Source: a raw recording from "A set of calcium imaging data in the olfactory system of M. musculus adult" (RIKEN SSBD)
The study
In vivo two-photon GCaMP imaging (Olympus FV1000) of the adult mouse olfactory system, from sensory neuron cell bodies in the epithelium to their axon terminals in bulb glomeruli and mitral/tufted cells. The collection was made to compare activity during nasal airflow (natural breathing, artificial sniffing or continuous flow) and during odors at several dilutions.

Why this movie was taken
It records olfactory sensory neuron (OSN) cell bodies in the olfactory epithelium of a living, anesthetized mouse expressing GCaMP3 (brighter when calcium rises). No odor is listed; sniff times and airflow condition are not given. Both panels show the same 394 x 111 µm field, 0.99 µm per pixel, enlarged 2x. Top: fluorescence, fixed contrast, gamma 0.8, lightly smoothed. Bottom: dF/F against the whole-movie mean, 3 µm blur, detector offset not subtracted: black no change, red +12%, yellow +32%, white +60% or more, blue -10%, cyan -20%. There are 160 frames, 0.125 s apart, covering 10.0 to 29.8 s of a 120 s recording. Motion and bleaching are not corrected, and because the baseline is the movie's mean, steady activity would not show as a change. The recording was not chosen for its content and may be uneventful.

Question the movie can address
Does fluorescence in the OSN cell bodies change over these 20 s with no odor listed, and if so, where and when?

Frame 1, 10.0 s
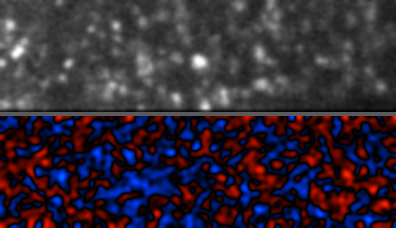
Olfactory sensory neurons are bipolar cells packed into the nasal epithelium, each sending a ciliated dendrite to the mucus and an axon to a glomerulus in the bulb. From other work, each neuron typically expresses one odorant receptor. Binding drives Golf and adenylyl cyclase III, cAMP opens cyclic nucleotide-gated channels, and calcium-activated chloride efflux deepens the depolarization. Calcium in the cell body then rises, largely through voltage-gated channels during spiking, and GCaMP3 reports it over hundreds of milliseconds. Some of these neurons also fire spontaneously or respond to airflow pressure, so activity is possible with no odor listed.

At this moment no cell body shows a convincing calcium transient. Scattered somata, roughly 10 µm across, stand out from dimmer neighbours, but resting brightness mixes calcium with GCaMP3 expression and depth; the brightest soma, near the middle of the field, sits close to its own mean. Changes of typically 3 to 4% either way, rarely above 10%, form a fine mosaic that ignores cell outlines, as expected from photon noise. One broader patch, over a hazy cluster of somata left of that bright cell, averages about 5% below its mean. Those cells may brighten later, though a small focus shift would look the same.

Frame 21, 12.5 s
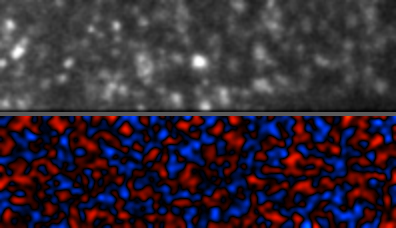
Most sensory neurons stay near their average calcium over these 2.5 s, but one may be in a raised state. The lower part of an elongated soma about 60 µm right of the brightest neuron averages about 5% above its mean throughout, while the tissue around it is only about 1% up. Single frames hide this, because noise of several percent rearranges each time; it shows only when the interval is averaged. A neuron firing steadily could hold GCaMP3 up in this way. A soma lying slightly nearer the focal plane would look the same, so I can't call it firing.

No soma shows a transient. From other work, even a short burst of spikes should leave GCaMP3 raised for several hundred milliseconds, across several frames and within one cell's outline.

The deep dip in the hazy cluster beside the brightest neuron lasts one frame. Those cells then average about 1% below their mean and no rise follows, so the dip was more likely noise or a slight tissue shift than the low phase before a response. No airflow-locked rhythm stands out so far.

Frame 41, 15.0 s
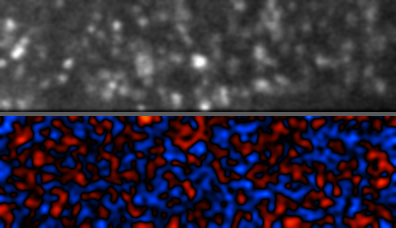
The elongated soma 60 µm right of the brightest neuron loses its raised fluorescence in this interval. From about 5% above its mean it drops to the mean around 13.0 s, within a second, and stays there. Calcium clearing from GCaMP3 after steady firing stops could fall at this speed. But the whole field dims by nearly 1% at the same moment, so a small focus shift that this cell shows most strongly is at least as likely.

No other soma changes clearly, and none shows a brief transient. The brightest soma holds its level. The strongest rise at 15.0 s lies at the field's upper edge, over dim tissue with no distinct soma. It was absent there at 14.6 s, and a similar spot in the dim lower right at 13.4 s also failed to persist, so both fit photon noise better than calcium.

In other work, odorant receptors themselves drive spontaneous OSN firing, and neurons with a defective receptor lack it (PMC7985084). Sparse firing of that kind probably admits too little calcium per spike for GCaMP3 to resolve here. The data therefore argue against strong, synchronized airflow responses in this interval, but not against sparse spiking.

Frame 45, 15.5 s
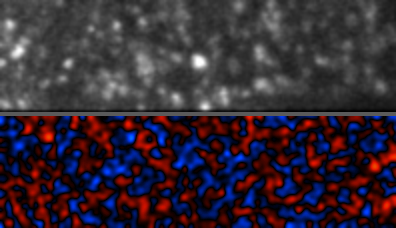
The sensory neurons show no calcium transient in this half second. The upper-edge rise that was strongest at 15.0 s had gone from that spot one frame later. This supports the noise reading, because calcium bound to GCaMP3 should decay over several frames. The strongest spot now, over dim tissue near the right edge, appears only in this last frame and matches no distinct soma.

The one feature that lasts longer is a weak dip, under about 10%, over the brightest neuron and the dimmer tissue around it from 15.2 s. Because it spreads beyond that cell's outline, a slight tissue or focus shift is more likely than falling calcium within the neuron. If the neuron had been firing tonically and then paused, I would expect the decline to stay within its soma. The dip is too close to the noise to decide.

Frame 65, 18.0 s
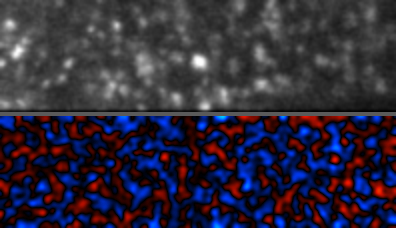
A single neuron appears to change state in this interval. The brightest of the small somata grouped below and left of the hazy cluster had averaged about 2.4% below its mean; from about 15.9 s it averages near or just above it, while the tissue around it stays level. The change is too small to see in any one frame. It fits a modest rise in that cell's firing and calcium, and it does not follow the field as a whole, but a slight change in its depth could do the same.

No brief transient stands clear of noise. The elongated soma 60 µm right of the brightest neuron reads about 6 to 8% high at 17.0 and 17.1 s, then about 8% low one frame later. Calcium leaving GCaMP3 would relax toward baseline over several frames, so this is a flicker rather than a burst.

The dip around the brightest neuron breaks up by 15.9 s, which fits neither a sustained fall in its calcium nor a lasting focus change. Weak dips recur to its right at 17.6 and 18.0 s, spread across several cells and the tissue between them. A shared pause in firing would be expected to follow the somata more closely, so small tissue motion or noise is more likely.

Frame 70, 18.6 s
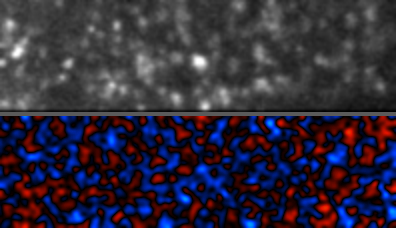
The elongated soma 60 µm right of the brightest neuron dims as a unit in this half second. From 18.1 to 18.6 s it stays about 3 to 7% below its mean in every frame, while the tissue around it falls by about 1%. A dip that holds its place for half a second and follows a soma is unlike the noise elsewhere. It could be falling calcium in a neuron that has stopped firing. But the whole field is also about 0.4% down and a weak dip covers the brightest neuron and its surroundings, so a slight focus shift to which this cell is sensitive may explain it.

No soma shows a transient rise. A loose group of weak rises at 18.5 s, right of the brightest neuron, spans several dim somata and the tissue between them, and has largely rearranged one frame later. A shared airflow response would probably persist longer in GCaMP3 and follow individual somata.

An arc of rises at 18.2 s, along the lower row of somata, is likewise gone by 18.3 s. It lies partly between and beside the cells, which also argues against firing.

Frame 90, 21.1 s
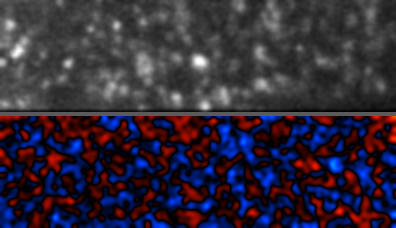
The elongated soma 60 µm right of the brightest neuron stays dim until about 20.0 s, averaging 4 to 5% below its mean, then recovers only partly, to about 2% below. A two-second depression confined to one soma could reflect lower firing and calcium. The cell's slow changes tend to follow those of the whole field in direction, though, and tissue within about 25 µm of the brightest neuron is also down by about 1.5% until roughly 20 s. A small depth shift therefore remains a strong alternative.

No soma shows a rise that persists. The strongest spot, at 20.7 s, lies up and to the right of the brightest neuron over dim tissue with no distinct soma. By 21.1 s that area has dipped below its mean. Calcium-bound GCaMP3 would be expected to fade back toward baseline rather than swing below it, so noise fits better than a burst of spikes.

At 21.1 s, weak rises are more common along the upper left edge and cross somata and the tissue between them, so a slight tissue movement or noise is likelier than shared firing. These cells show no recurring rise that would suggest strong airflow drive, but with airflow and sniff times unknown, I can't tell whether they were being stimulated.

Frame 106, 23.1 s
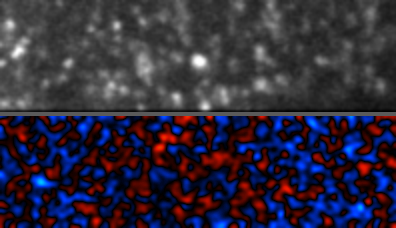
The small soma below and left of the hazy cluster rises again, from near its mean before 21.5 s to about 4% above it near 22.0 s, and stays raised to the end of this interval. The surrounding tissue stays level and the field as a whole does not brighten in step. This makes it the best candidate here for a real rise in one neuron's calcium, probably through faster firing. A gradual change in its depth remains possible. The upper right rim of the hazy cluster also brightens by about 4% near 22 s, more than the tissue's sideways shift of roughly 0.15 µm should cause, but as a patch rather than a whole cell.

No brief, large transient appears. The brightest neuron stays near its mean. A broad dip at 22.1 s spans two somata right of it and the tissue between them, but breaks up by 22.5 s.

Anesthetized rodents breathe about two to four times per second, and OSN terminals lock to that rhythm in other work (PMC7378796). GCaMP3 decays slowly enough to blur weak drive at that rate into a nearly steady level, which this baseline would hide. The data argue against large, separate responses, not against weak breath-by-breath activity.

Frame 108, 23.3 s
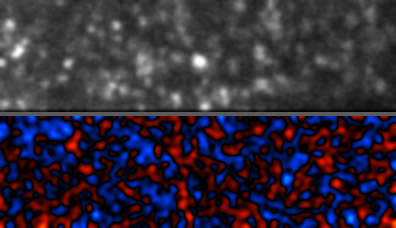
The sensory neurons show no calcium transient in this quarter second, and the brightest neuron stays near its mean. The most structured change is a broken strip of weak rises at 23.3 s, running between the brightest neuron and the hazy cluster toward the lower row of somata. It passes beside the cells rather than filling one, and is not evident as a strip at 23.2 s. A single frame cannot tell a brief signal in a thin process from a chance alignment of noise, and the noise reading is simpler.

The hazy cluster gives a further check. Its lower part goes from weakly above its mean at 23.1 s to weakly below at 23.3 s, with the dip spilling into dim tissue beside it. Calcium leaving GCaMP3 would more likely relax toward baseline within the cells, so noise or slight tissue movement fits better than firing that stopped.

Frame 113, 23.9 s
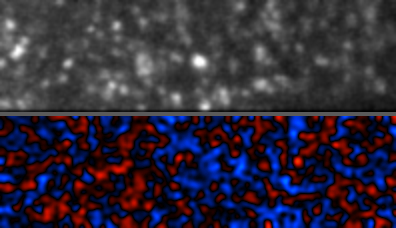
The sensory neurons still show no calcium transient, and the brightest neuron and its clustered neighbours hold their brightness and position through 23.9 s. The closest candidate is a weak rise at 23.4 s alongside the brightest neuron, reaching toward the lower row of somata. It lies mostly beside the cell and has largely broken up one frame later, too soon for calcium leaving GCaMP3.

At 23.9 s, weak rises cover parts of the hazy cluster and tissue farther left, while weak dips spread around and beyond the brightest neuron. Opposite changes could in principle reflect neurons with different receptors, but these patches cross somata and the tissue between them and were not organized this way one frame earlier. Noise, perhaps with slight tissue movement, is simpler. The cluster's rise would become more interesting only if it persisted within those cells. Sparse or steady firing remains possible.

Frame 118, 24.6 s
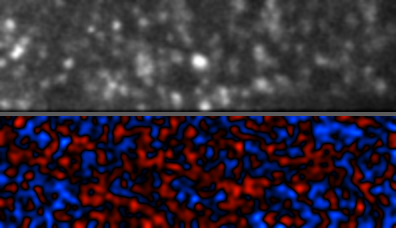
The sensory neurons again produce no calcium transient through 24.6 s, and the rise over the hazy cluster does not pass the persistence test I set. It had largely broken up by 24.1 s. A weak, patchy rise returns over part of the cluster at 24.3 s, but those cells are near their mean by 24.6 s. A burst of spikes should give a quick rise and then a slower decay within the same somata, so this flicker is more likely noise. The surrounding dip near the brightest neuron also disperses, which weakens the idea of opposite responses.

At 24.6 s, a weak rise lies right of the brightest neuron, mostly between somata, while a broad dip covers dim tissue toward the upper right. Neither was organized this way one frame earlier. A shared pause in firing is unlikely where few cell bodies are distinct; noise or slight tissue movement is simpler.

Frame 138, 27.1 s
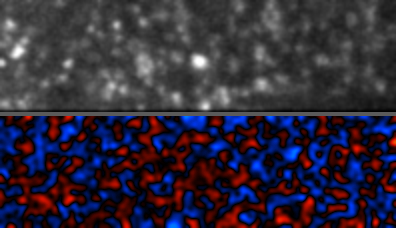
The brightest neuron gives the cleanest reading, because its larger photon count halves its fractional noise, and it shows movement rather than firing. From about 25 s its upper rim averages about 4% above its mean while its lower rim stays level. Calcium admitted by its spikes should brighten the whole soma. The tissue has by now shifted about 0.2 µm toward that side, which would brighten one rim in this way, though a depth change may add to it.

Two well-separated somata, one near each end of the field, have dimmed slowly: both began above their means and now average roughly 2 to 4% below. Their steady decline follows the same slow shift, so drift or bleaching is likelier than two neurons quieting together. The small soma below and left of the hazy cluster stays about 2% above its mean, without following the field. It remains the best candidate for a neuron in a more active state.

No soma shows a brief transient. The dim tissue toward the upper right carries a loose network of rises at 25.4 s that breaks up by 25.8 s, and dips are common there at 26.7 and 27.1 s. These swings do not follow distinct somata, so they are poor evidence for shared airflow drive.

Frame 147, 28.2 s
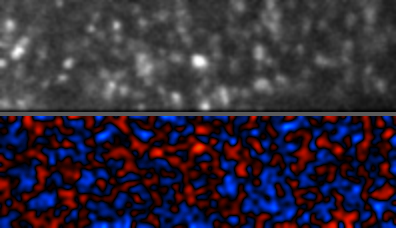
The small soma below and left of the hazy cluster probably leaves its raised state near the end of this interval. After averaging about 2% above its mean for some six seconds, it averages about 1% below from 27.8 to 28.2 s. Falling calcium after firing slows would look like this, but four noisy frames are too few to be sure.

No other neuron shows a change that counts as a response, and there is no brief transient. The upper rim of the brightest neuron stays a few percent high without building, as expected if the tissue has simply settled in a slightly shifted position. The most compact change is a patch at 27.9 s, above and to the left of that neuron. It lies mostly over dim tissue and has largely broken up by 28.2 s.

A soma in the lower row, right of the brightest neuron, gives a useful check. A weak rise lies over or beside it at 27.9 s, but by 28.2 s a broad dip covers it and the tissue around it. GCaMP3 should relax toward baseline after spiking, not fall below it so quickly, so noise or slight tissue movement is likelier. Rises beside hazy somata near the upper edge at 27.4 s likewise disperse by 27.7 s.

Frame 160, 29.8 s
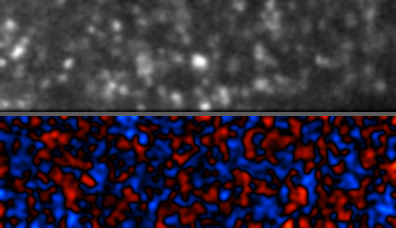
The sensory neurons end the movie without a brief calcium transient, but not all at the level where they began. The small soma below and left of the hazy cluster, raised from about 21.7 to 27.7 s, now averages roughly 2% below its mean, so its rise was a slow, reversible change of about 5% from trough to plateau. The two somata near opposite ends of the field finish 4 to 5% below their means after a steady decline, which fits drift or bleaching. A weak rise at 29.8 s over and beside two small somata well left of the hazy cluster spills into the tissue between them, and with no later frame its persistence can't be tested. A stronger patch low on the right lies over dim tissue, not within a distinct cell. A compact rise at 28.4 s, above and right of the brightest neuron, had largely broken up by 28.7 s.

Across these 20 s, most cells were probably at rest or firing too sparsely or steadily for GCaMP3 to resolve. One or two may have slowly changed their firing, though a depth shift could mimic that. Large, separate responses are unlikely, but without airflow times or an odor test, the quiet can't show whether these neurons are insensitive to airflow or simply were not stimulated.

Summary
Olfactory sensory neurons turn odorant binding into cAMP, channel opening and spikes. Their somata then take up calcium, which GCaMP3 reports over hundreds of milliseconds. Some also fire spontaneously or respond to airflow pressure, as known from other work.

From 10.0 to 29.8 s, these neurons showed no detectable brief calcium transient. Frame-to-frame fluctuations, typically 3 to 4%, crossed cell outlines and were slightly larger over dim tissue, as expected from photon noise. Under that noise, a few somata changed slowly by 4 to 10%, visible only after averaging a second or more. A small soma below and left of the hazy cluster rose in steps near 15.9 and 21.7 s and fell near 27.7 s. An elongated soma 60 µm right of the brightest neuron fell near 13.0 s and again near 18.1 s, then recovered. Two somata near opposite ends of the field dimmed steadily. The brightest neuron changed mainly at one rim, as a tissue shift of about 0.2 µm would produce.

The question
Partly answered. Fluorescence does change in individual somata, slowly and weakly, at the places and times above; whether calcium changed is not settled. The small soma is the best candidate, because its surround stayed level and it did not follow the field. The elongated soma's falls coincided with field-wide dimming of under 1%, so a focus shift is likely to contribute. The two steady declines match drift or bleaching. Sideways movement is too small to explain changes centred on a soma; movement in depth can't be excluded.

No brief event was found. In a typical soma, a 15% rise decaying over 0.4 s would have stood out about nine times in ten, a 10% rise about half the time, and a 5% rise almost never. No rhythm at breathing rates stands out when the somata are averaged. Isolated spikes, weak breath-by-breath activity and constant firing remain possible, and without airflow times the quiet doesn't show insensitivity to airflow.

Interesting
1. One neuron may have shifted its firing for about six seconds with no odor listed. Receptor-driven spontaneous firing varies among OSNs in other work (PMC7985084), so this is plausible. My confidence is low to moderate. A calcium-insensitive co-label, or the remaining 100 s of the recording, would separate calcium from depth.

2. A few somata are much brighter than their neighbours throughout. This could reflect uneven GCaMP3 expression, depth or higher tonic calcium. The brightest is clipped at the display's white level, so the movie can't show whether its nucleus is filled. That would matter, because nuclear-filled GCaMP3 neurons can have weaker calcium responses (PMC7606991). Unclipped, higher-resolution imaging would tell.

3. The somata hold position to about 0.2 µm over 20 s, so the epithelium is mechanically steady in the plane; its depth is unknown. Averaging each soma's signal against recorded breathing, then blocking the nostril or adenylyl cyclase III, could reveal weak airflow-driven activity hidden here.

